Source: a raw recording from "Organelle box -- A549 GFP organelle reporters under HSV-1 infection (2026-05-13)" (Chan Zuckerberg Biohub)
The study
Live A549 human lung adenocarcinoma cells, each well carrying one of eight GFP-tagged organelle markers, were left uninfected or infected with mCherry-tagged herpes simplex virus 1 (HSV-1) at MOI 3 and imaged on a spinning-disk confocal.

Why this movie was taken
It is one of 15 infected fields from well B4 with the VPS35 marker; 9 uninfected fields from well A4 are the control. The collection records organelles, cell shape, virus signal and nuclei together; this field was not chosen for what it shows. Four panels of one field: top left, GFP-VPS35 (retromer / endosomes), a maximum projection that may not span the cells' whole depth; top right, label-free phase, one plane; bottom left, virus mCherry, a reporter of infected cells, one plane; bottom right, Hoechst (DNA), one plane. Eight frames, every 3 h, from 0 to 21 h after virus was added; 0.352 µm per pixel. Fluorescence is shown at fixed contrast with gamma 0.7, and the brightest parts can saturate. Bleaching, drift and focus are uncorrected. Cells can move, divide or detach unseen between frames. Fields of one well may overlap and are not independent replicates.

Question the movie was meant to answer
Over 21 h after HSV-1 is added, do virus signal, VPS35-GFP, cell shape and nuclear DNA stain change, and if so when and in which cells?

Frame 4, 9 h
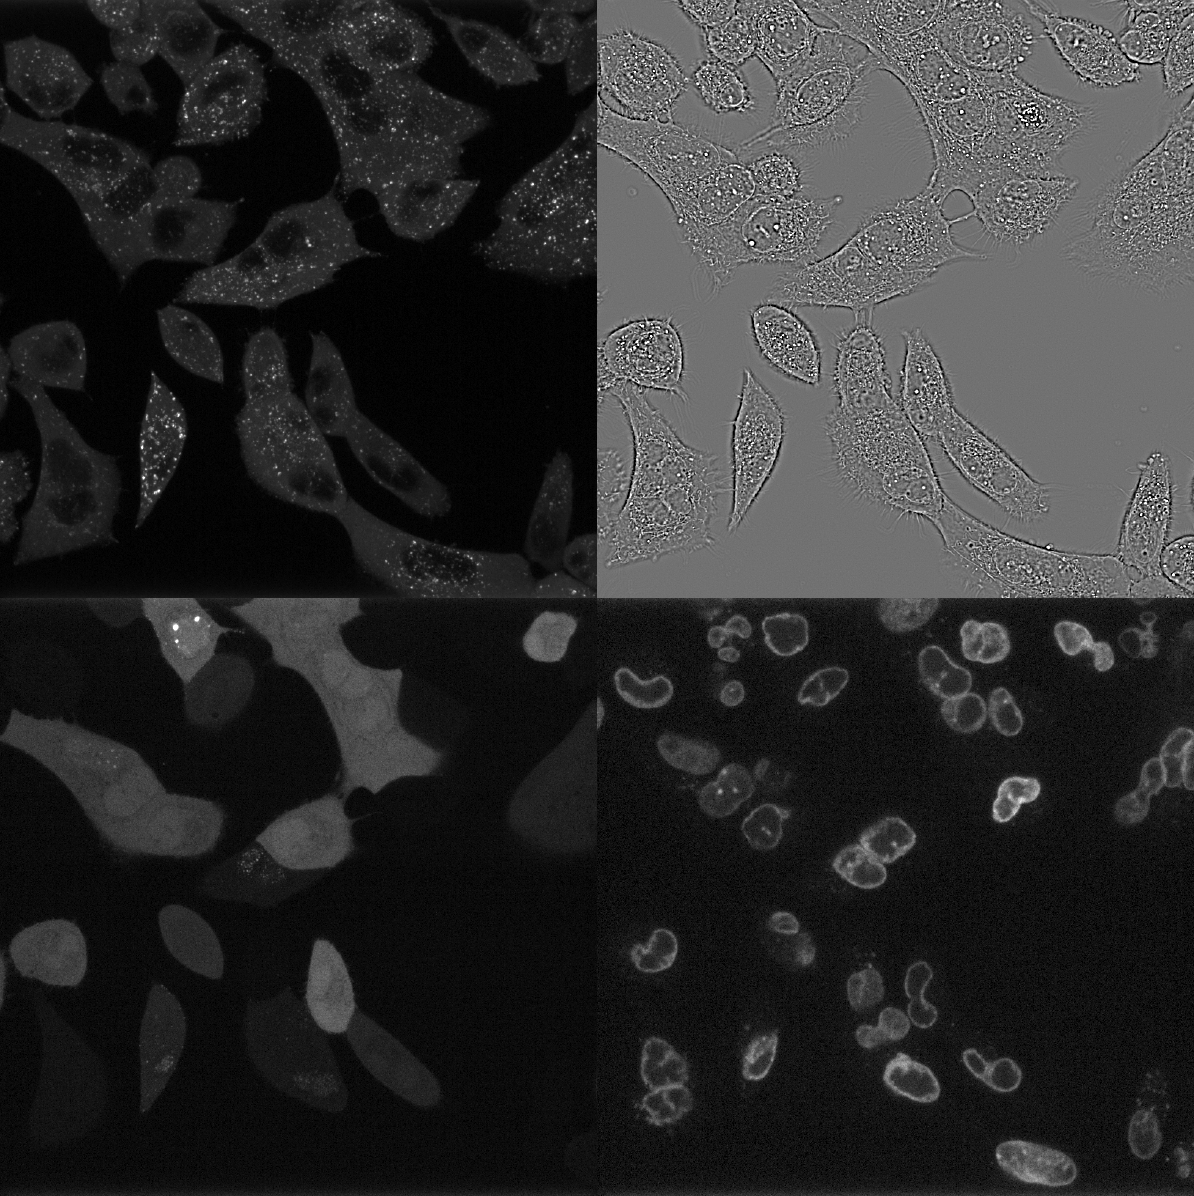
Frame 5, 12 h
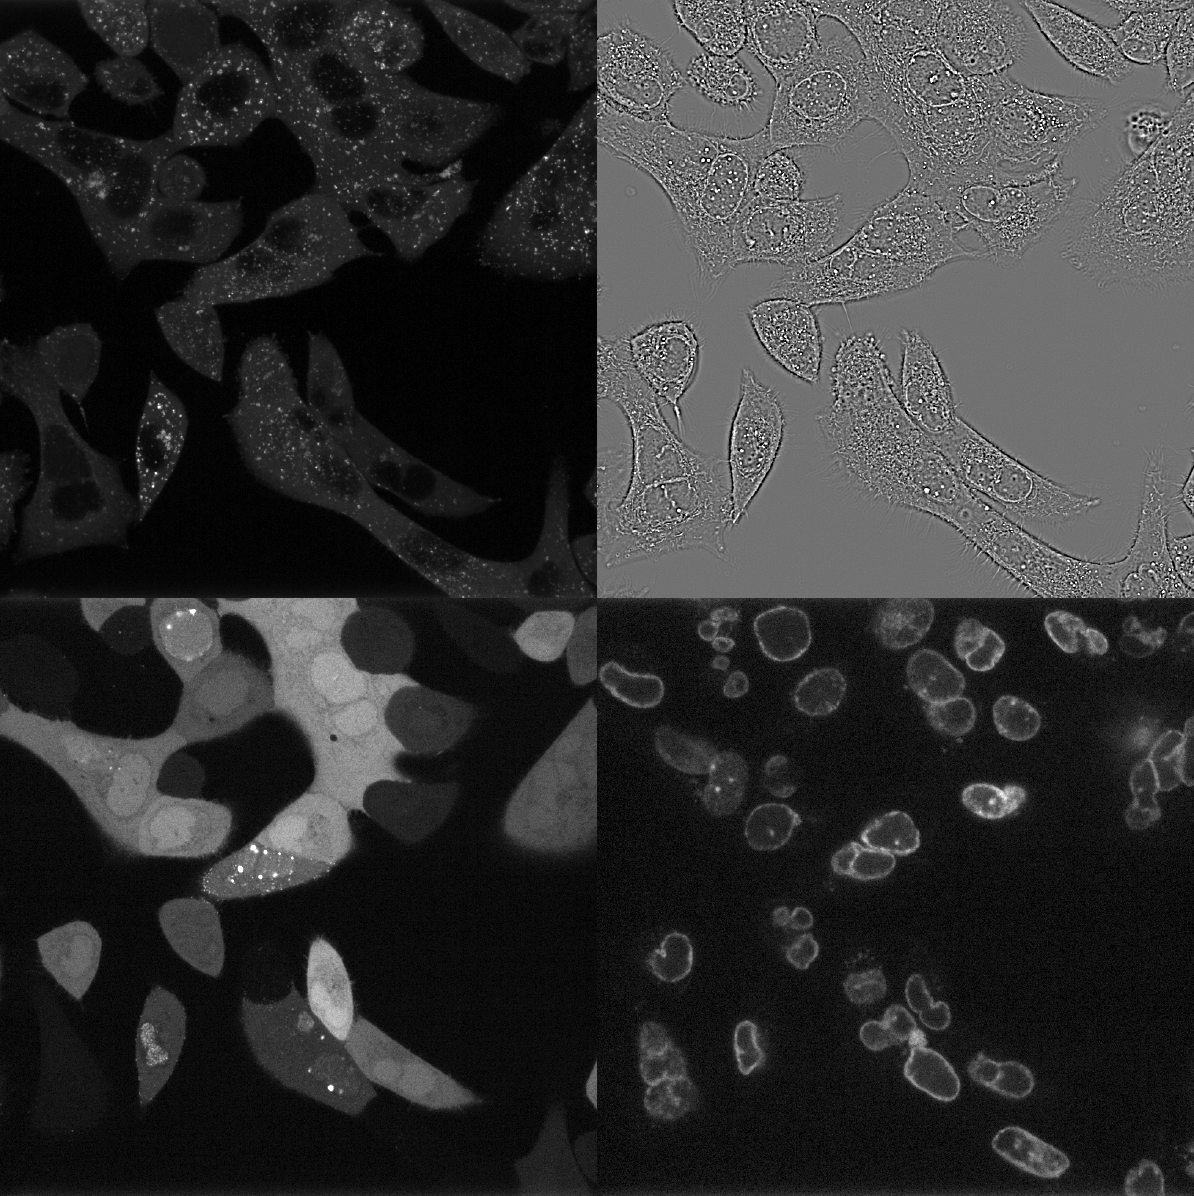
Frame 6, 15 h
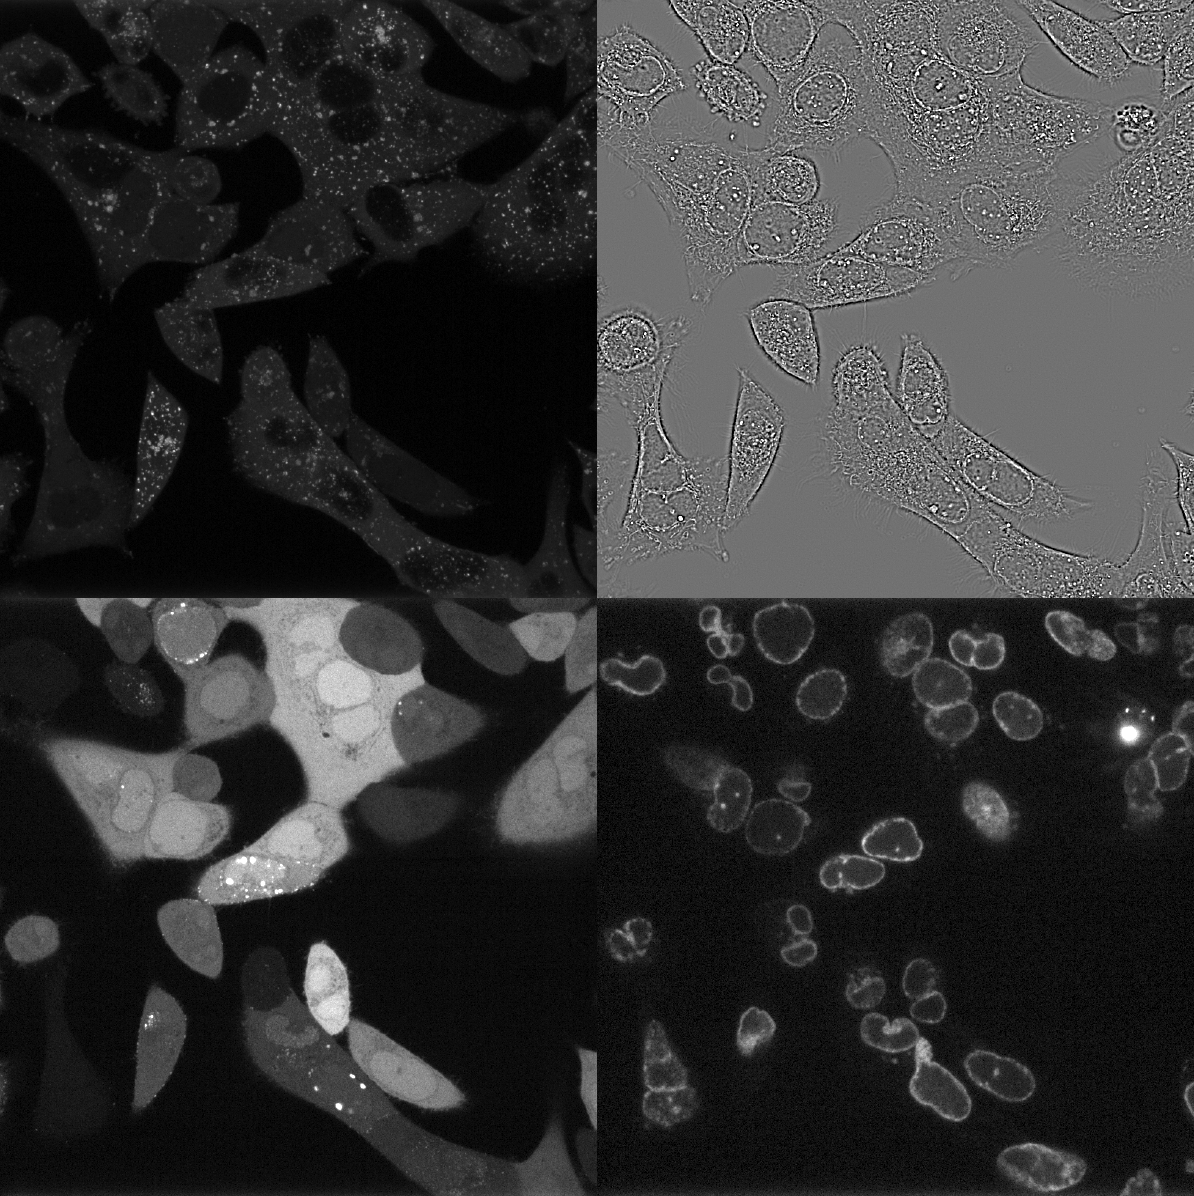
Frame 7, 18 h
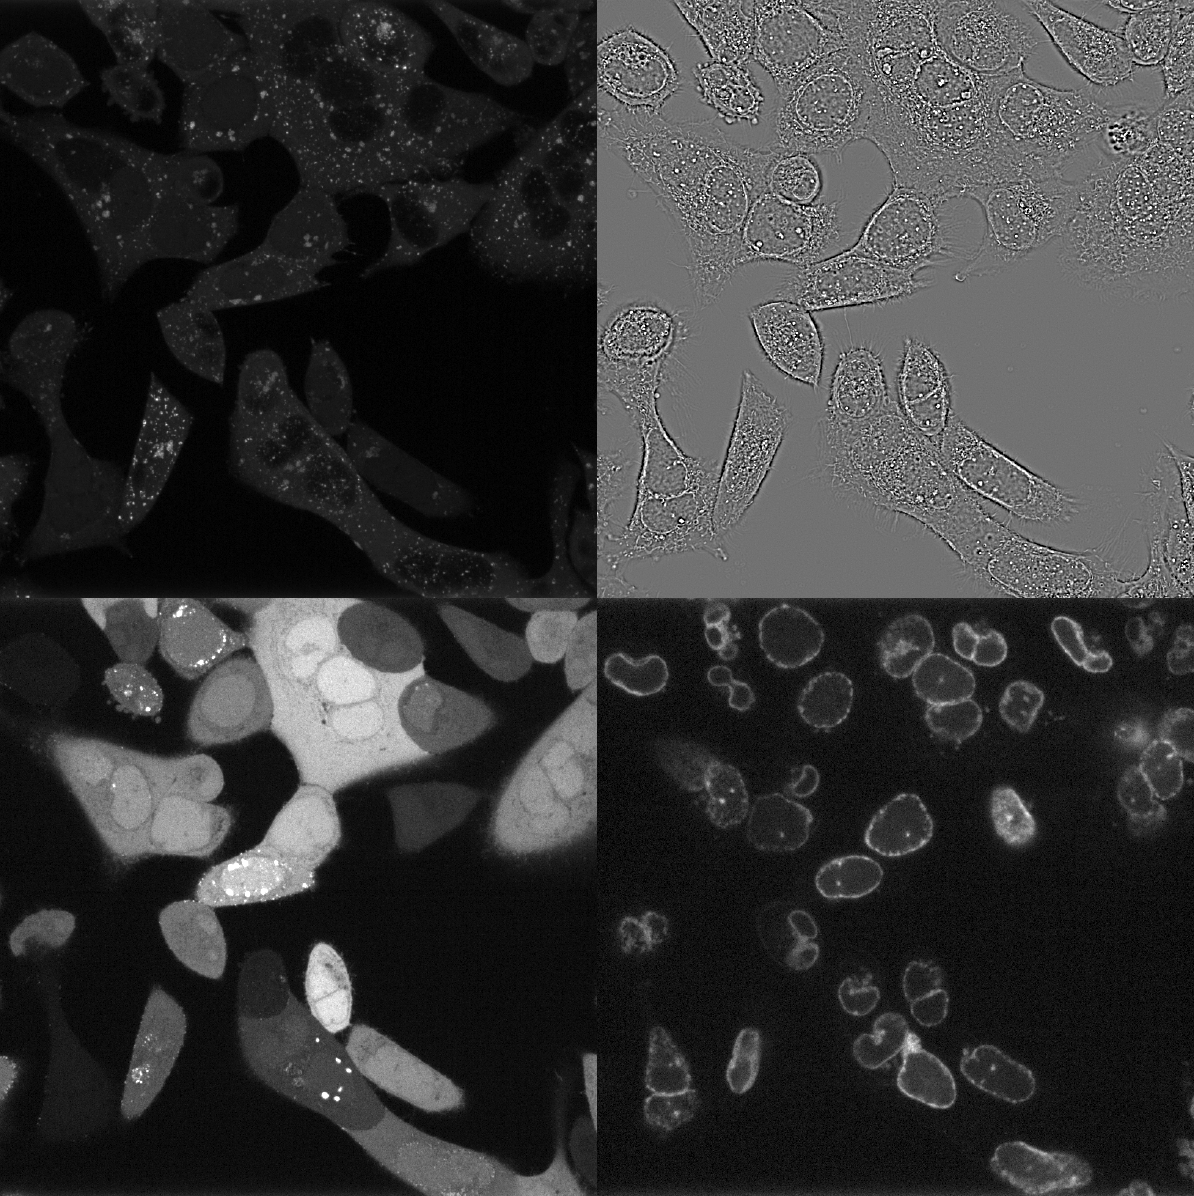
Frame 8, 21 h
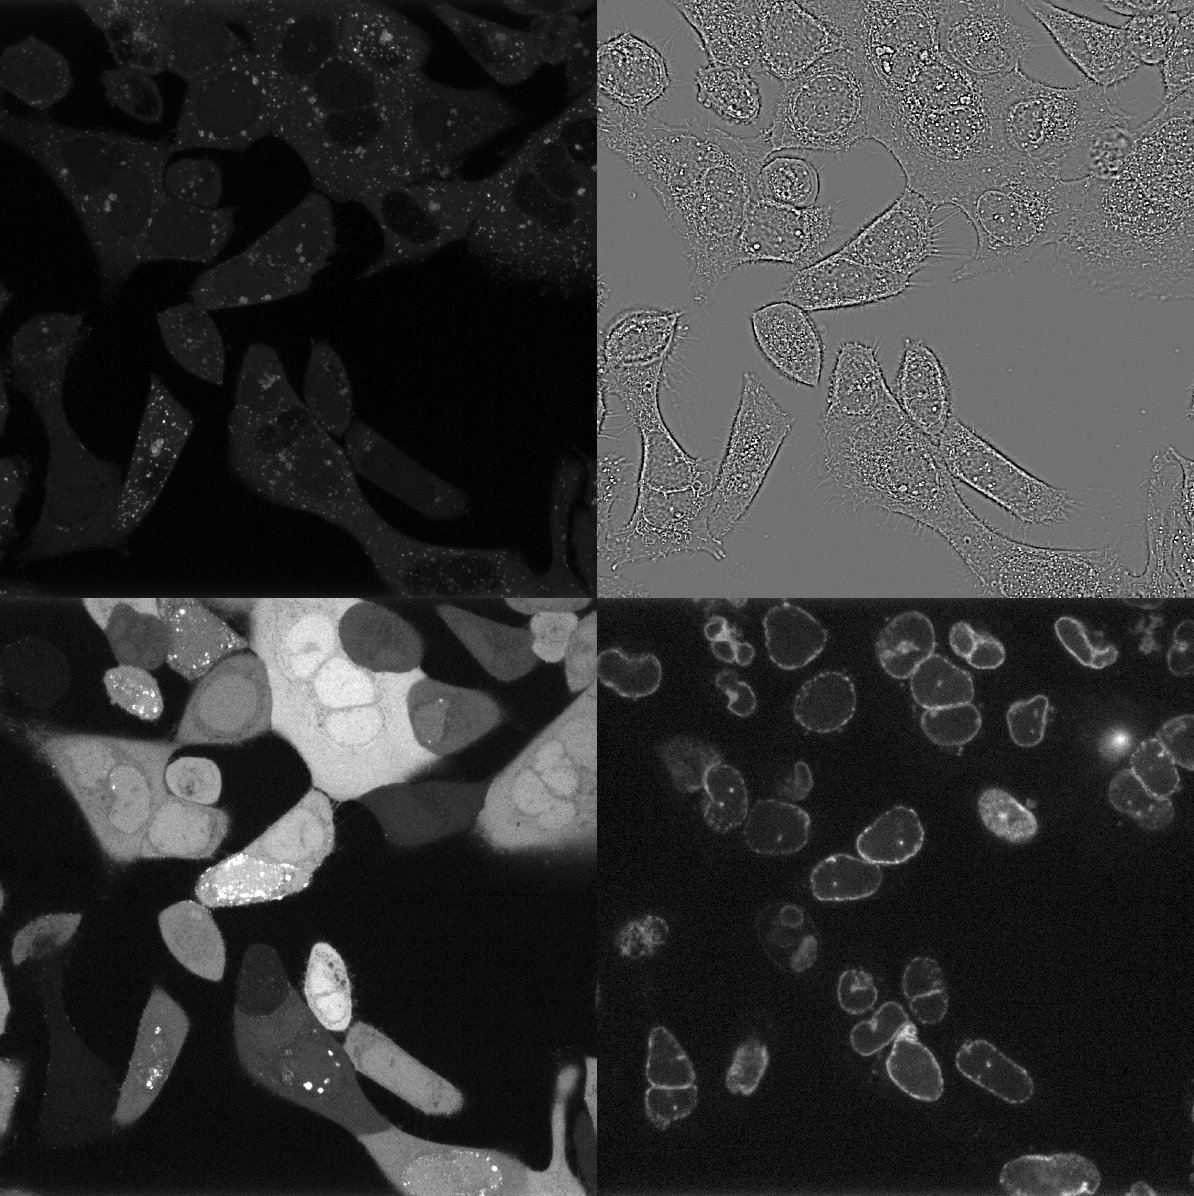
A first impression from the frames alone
Reporter foci form early in dim cells, while some of the brightest cells stay diffuse to 21 h. Frames: at 9 h three dim cells already hold fine nuclear specks, and the small contracted cell shows specks at 15 h while its diffuse mCherry is very low. The multinucleate and bright spindle cells hold far more mCherry but stay mostly smooth to 21 h. Most cells keep their early pattern, although the bottom cell changes from diffuse at 18 h to granular at 21 h. Inference: foci are not simply condensation above a reporter concentration threshold. Cells may differ in a scaffold or capsid partner, in late gene expression, or in the form of reporter (fusion protein versus cleaved or free mCherry, or a mixed virus stock). The tag is not specified, so a trivial construct explanation remains open.

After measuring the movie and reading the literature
Viral red tag forms dots only sometimes
In four fields from one well of herpes-infected lung cells, some cells gather the virus's red tag into dots that grow into blobs, while others, including 17 of 29 tracked bright cells, stay evenly red to 21 hours; the cause was not tested, but a mix of tag forms is a likelier one than a new cell response.

What causes the difference described here is untested: the files hold no tag identity, stock sequence, blot, capsid stain or z-stack.

In this infected field the viral mCherry takes two appearances. In some cells it begins as fine nuclear grains, later joined or replaced by larger foci, cytoplasmic dots and cell-edge puncta. In others it fills the cell smoothly to 21 h, even in very bright cells. Of 29 tracked cells in four fields that became bright, 17 never showed more than one spot, 6 reached four or more and 6 fell between. The first reader's details need correction: the bottom cell is granular from 15 h, the beaded-rim cell is bright, not dim, and 7 of 63 tracks pass from smooth to focal, so classes are not strictly kept.

The same appearances occur in all three other infected fields opened, but all are one well. One uninfected field has no comparable spots. At 21 h, 22 segments had foci and 76 had at most one; diffuse signal did not differ (AUC 0.49), though a merged segment biases this. A simple concentration threshold is not supported.

Could imaging produce the split? The red channel is one plane, not a projection or average, reduced in size and in 8-bit with gamma. Foci off the plane, or single capsids blurred by reduction, would be missed. Synthetic grains of 9 h strength were found in 5 of 120 tries in bright cells against 96 of 96 in dim ones, so the early contrast is largely a detection limit. Strong late foci were recovered in 194 of 200 tries at diffuse 300-500, but 41 of 70 in the brightest, and weaker ones less often. Lack of strong in-plane foci is thus credible for moderately bright cells; lack of weak foci is not.

Are diffuse cells merely behind? Over all nuclei their DNA is less marginated (15 h p<0.01; 21 h p=0.03), which favours delay. Bright diffuse cells are not distinguishable from focal ones (p=0.26, small n). Delay stays a serious rival (0.28).

The nearest paper opened, PMC3432071, shows tagged VP26 going from single capsids to 'grainy' nuclei and aggregates. PMC3116869 shows punctate nuclei with one virus and homogeneous fill with another. PMC5977239 notes reversion of VP26 fusions, but to dark virus. I infer a capsid-type fusion plus a cell-filling form from a mixed stock (about 0.45). The record names neither. What is left as new is small: a live record of the split in one well. Users should score mCherry pattern and intensity separately.

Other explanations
1. One fusion virus; diffuse cells delayed or stalled before capsid assembly, ~0.28. For: over all nuclei margination is lower in diffuse than focal cells (15 h 1.22 vs 1.55, p<0.01; 21 h 1.21 vs 1.44, p=0.03), and 7 of 63 tracks go from smooth to focal. Against: bright diffuse cells are not distinguishable from focal ones at 15 or 21 h (p=0.27, 0.26; n=13-23 per class, low power), and 17 of 29 bright tracks never had >1 spot.
2. One fusion virus; tag cleaved or released to a cell-specific degree, ~0.12. For: every focal cell has a diffuse pool. Not testable here.
3. Masking by diffuse signal, single plane or image reduction, as a full explanation, ~0.12. For: 9 h-strength grains found in only 5/120 tries in bright cells; peak-320 foci in only 41/70 in the brightest. Against: 194/200 recovered at diffuse 300-500; 35 segments at 200-500 have <=1 spot at 21 h; nuclear rims of the bright examples are in focus.
4. Condensation above a reporter threshold, ~0.03. Against: foci at diffuse 17-19 at 9 h, and <=1 spot in 18 of 29 segments above 400 at 21 h.
5. GFP bleed-through or autofluorescence, ~0.01.

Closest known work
NEAREST: PMC3432071 (opened): VP26-XFP HSV-1 in fixed cells, classed none/single/grainy/aggregate over 4-12 h; aggregates in 25% of nuclei at 6 h and 70% at 10 h with one GFP fusion. Same: grains, aggregates, cell-to-cell differences. Differs: known construct, fixed cells; no persistently bright diffuse class in the passages read.
PMC3116869 (opened): pseudorabies VP26-mRFP (punctate nuclear, later cytoplasmic) with a second virus whose dTomato fills cells. Same: both patterns, and dual-infected cells. Differs: deliberate two-virus design, neurons, another virus; dual cells were marked by other colours.
PMC5977239 (opened): VP26-mNeonGreen HSV-2; says earlier VP26 fusions aggregated and some reverted to non-fluorescent virus.
PMC12716837 (opened): eYFP-VP26 marks nuclear capsids; infected cells progress at different rates.
PMC5676043 (opened): single-cell HSV-1 variability with a CFP reporter; its foci are host proteins.
PMC5671993, PMC10374626, PMC12153267, PMC5138200 (not opened): abstracts on cell-to-cell variability or number of expressed genomes.
LEFT AS NEW: only the live 21 h record of a focal/diffuse split with an unspecified mCherry HSV-1 in A549 cells of one well.

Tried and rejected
Saturation (0.17% of pixels); GFP bleed-through as main source (the GFP is a projection and the red one plane, so this comparison is imperfect); autofluorescence; focus, for the examples shown; reporter threshold. Inverse relation of foci to brightness: not supported (AUC 0.35-0.49, all p>0.1) and at 9 h biased by masking. A strict rule that each cell keeps its class: not supported (7 of 63 tracks cross). A first script returned nothing and was rewritten.

